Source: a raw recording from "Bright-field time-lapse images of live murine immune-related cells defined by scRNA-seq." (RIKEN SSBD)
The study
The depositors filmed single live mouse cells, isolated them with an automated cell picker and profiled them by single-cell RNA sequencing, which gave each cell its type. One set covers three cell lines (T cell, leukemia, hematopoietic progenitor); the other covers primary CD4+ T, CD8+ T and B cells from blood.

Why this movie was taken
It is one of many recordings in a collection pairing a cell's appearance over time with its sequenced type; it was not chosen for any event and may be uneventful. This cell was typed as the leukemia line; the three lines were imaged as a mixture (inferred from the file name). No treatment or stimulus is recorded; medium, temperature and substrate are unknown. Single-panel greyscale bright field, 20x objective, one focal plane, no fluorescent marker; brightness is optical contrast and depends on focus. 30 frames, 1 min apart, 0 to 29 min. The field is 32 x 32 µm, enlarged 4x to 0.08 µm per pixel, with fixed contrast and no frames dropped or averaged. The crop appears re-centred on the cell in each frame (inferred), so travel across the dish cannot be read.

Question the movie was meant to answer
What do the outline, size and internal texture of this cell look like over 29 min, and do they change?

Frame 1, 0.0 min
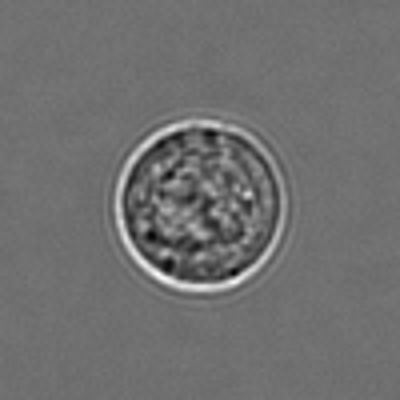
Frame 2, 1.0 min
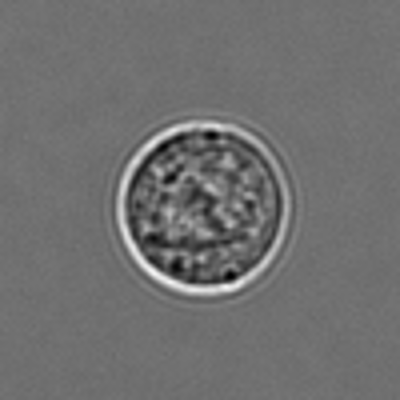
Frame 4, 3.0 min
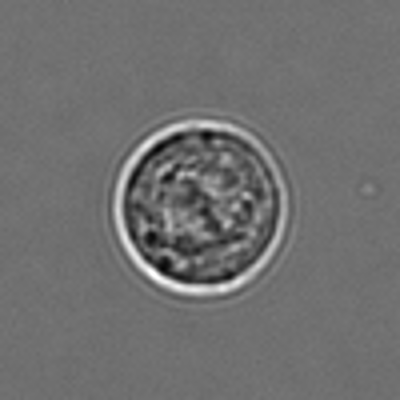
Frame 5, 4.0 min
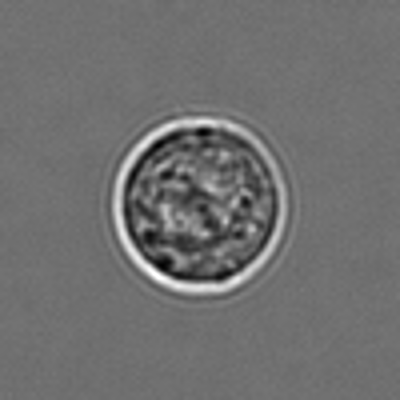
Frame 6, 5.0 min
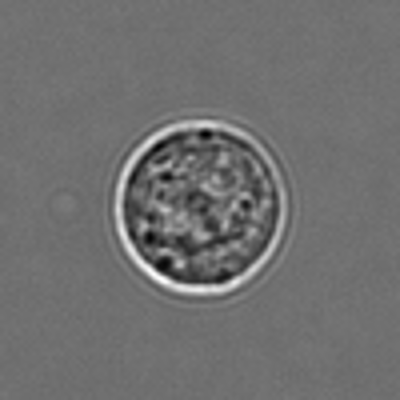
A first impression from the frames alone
A cell that looks like a free sphere turns far too little to be freely suspended. Seen: cortical landmarks stay near their angular positions for 29 min, and the notes measure whole-cell turns of only about 1-3 degrees, with a return by 12 min. Established: a free sphere has rotational diffusion kT/(8 pi eta r^3). My estimate, for a radius of about 6.5 µm in water-like medium, is a typical in-plane turn of about 15 degrees per minute and tens of degrees over 29 min. A nearby wall only modestly slows spin about the vertical axis. Inference: the cell is probably held by adhesion, thin tethers or a viscous or gel-like medium, despite having no visible spreading or foot. The small turn and return at 6-12 min would then be motion within an elastic or multi-point hold. This sharpens note 5, which left an unattached sphere open.

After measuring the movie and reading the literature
Round leukemia cell is stuck, not floating
One leukemia cell that looks like a loose ball turned by at most about 3 degrees and shifted only about 1 micrometre in half an hour, far less than thermal jostling would move a free ball, so it was held by something that cannot be seen here, most probably ordinary sticking to the dish.

What holds this cell was not tested and cannot be from these images: there is no view of the contact, no adhesion block, no medium record, and no known free cell to compare. What can be measured is that the cell is held.

A living cell about 13 um across, free in medium, should be turned constantly by thermal motion. The first reader noticed that this smooth, round leukemia cell does not turn, and the pixels agree. Matching the interior texture around the full circle places 30 of 30 frames within 2 degrees of the first. The largest turn found between any sampled pair is 3.2 degrees. The method recovers imposed turns of 2 to 170 degrees. A free sphere would turn 16-19 degrees each minute. The crops were not rotated to hide this: the background of 29 of 29 frames keeps its orientation within 1 degree.

Translation is a second line of evidence. A faint fixed pattern in the background survives the re-centring of the crop and gives its shifts. The cell wandered over 1.3 by 0.4 um in 29 minutes, with steps of 0.1-0.2 um per minute, against 1-2 um for a free cell.

The reader's small turn is real. At 7-9 min all four quadrants turn the same way by about 2-3 degrees. Most of the cell then turns back by 13 min, but one quadrant does not, and the quadrants differ by 1.3 degrees, so the interior is not a rigid body. The reader's inference of an elastic or multi-point hold remains unproven: confined random motion would also return, and this is one event.

The simplest cause is a settled cell sticking to the dish. Two of two trackable debris bodies on other plates also stay put, although 12 of their 13 steps touch the crop edge and two show a 3 px misfit there. A viscous or gel medium is less likely but not excluded. The turn levels off after 5 min, and cells on other plates move freely, yet they do so actively, and no viscosity could be measured.

None of five other movies shows a quiet round cell (median frame-to-frame correlation 0.31-0.39 against 0.89), so the finding rests on one cell.

The nearest paper opened tracks rotation of rolling HL-60 leukemia cells to read adhesion; another shows confined motion of surface-held particles. What is left as new is one measurement in a resting mouse cell. It is sound and ordinary: a warning that this round cell is not an unattached one, and that travel can be recovered from the background.

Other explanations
1. Viscous or gel-like medium, about 12%. For: medium unrecorded; about 400-fold viscosity would match the 1-min variance; no viscosity could be measured; the early rise of the turn with lag (0.81 to 1.50 degrees over 1-5 min) and stationary debris both fit a gel too. Against: the turn then levels off (which a simple viscous fluid would not give); 5 of 5 other cells, on other plates, deform or travel by microns per minute, although by active force; two specks each appear in a single frame (4 and 6; 5.1 and 6.2 sd; picture), identity and speed unknown.
2. Specific adhesion or elastic tethers, about 10%. For: a real 2-3 degree whole-cell turn at 7-9 min that mostly reverses. Against: a confined random motion also returns; one event, no tether seen, no block; one of four quadrants did not come back.
3. Crops were rotated to keep orientation, under 1%. Tested: the background of 29 of 29 frames matches frame 1 within 1 degree (28 of 29 within the 0.5 degree grid error); an imposed 3 degree turn was recovered as 3.5. Other cells are not aligned.
4. Texture comes from the optics and not the cell, about 1%. Against: it changes slowly and keeps its place in the cell while the cell moves about 1 um relative to the background pattern.
5. Dying or inert cell passively stuck. Overlaps with the best explanation; cell health is not measured.
6. Freely suspended sphere, about 1%.

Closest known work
Nearest opened: PMC5349612 (passages read), which tracks the rotation angle of single HL-60 leukemia cells on a P-selectin surface and reads adhesion from it. Same: label-free rotation tracking of a round leukemia cell as an adhesion readout. Differs: shear flow, human cells, known ligand, rolling and not standing still.
PMC5491521 (opened, passages read): bacteria and inert particles held on a surface show confined Brownian motion with a mean-squared displacement that levels off, explained by multiple reversible tethers. Same: confinement as a sign of holding. Differs: bacteria, nanometre amplitudes, second timescales, translation only.
PMC9269970 (abstract only): poly-lysine in medium anchors cells; no evidence that it was used here.
What is left as new: only this measurement in one mouse leukemia cell at rest, and the recovery of travel from the background pattern of this dataset.

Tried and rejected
My first view that the 7-9 min turn could be organelle movement was dropped: four of four quadrants turn together. Cropping and processing: there is no averaging or frame dropping by the record; re-centring removes travel but not rotation, and background rotation was tested. The 4x enlargement cannot produce a stable texture, though it limits fine angles (1 native px is about 3.7 degrees at 5 um radius). Background tracking to recover travel worked here in 29 of 29 steps but failed on some steps of plate5_72 and plate12_81, where the best peak was no higher than the next or the shift hit the search edge. Sign of the shift: subtracting gives smaller steps (0.21/0.11 um) than adding (0.26/0.34), which partly rests on expecting a slow cell. Rotation angles in other movies are not used, as correlations are too low. Medium viscosity from debris was not obtainable. A rolling test from the y drift was dropped because equatorial features do not move sideways when a sphere tilts; small tilts are therefore not measured.

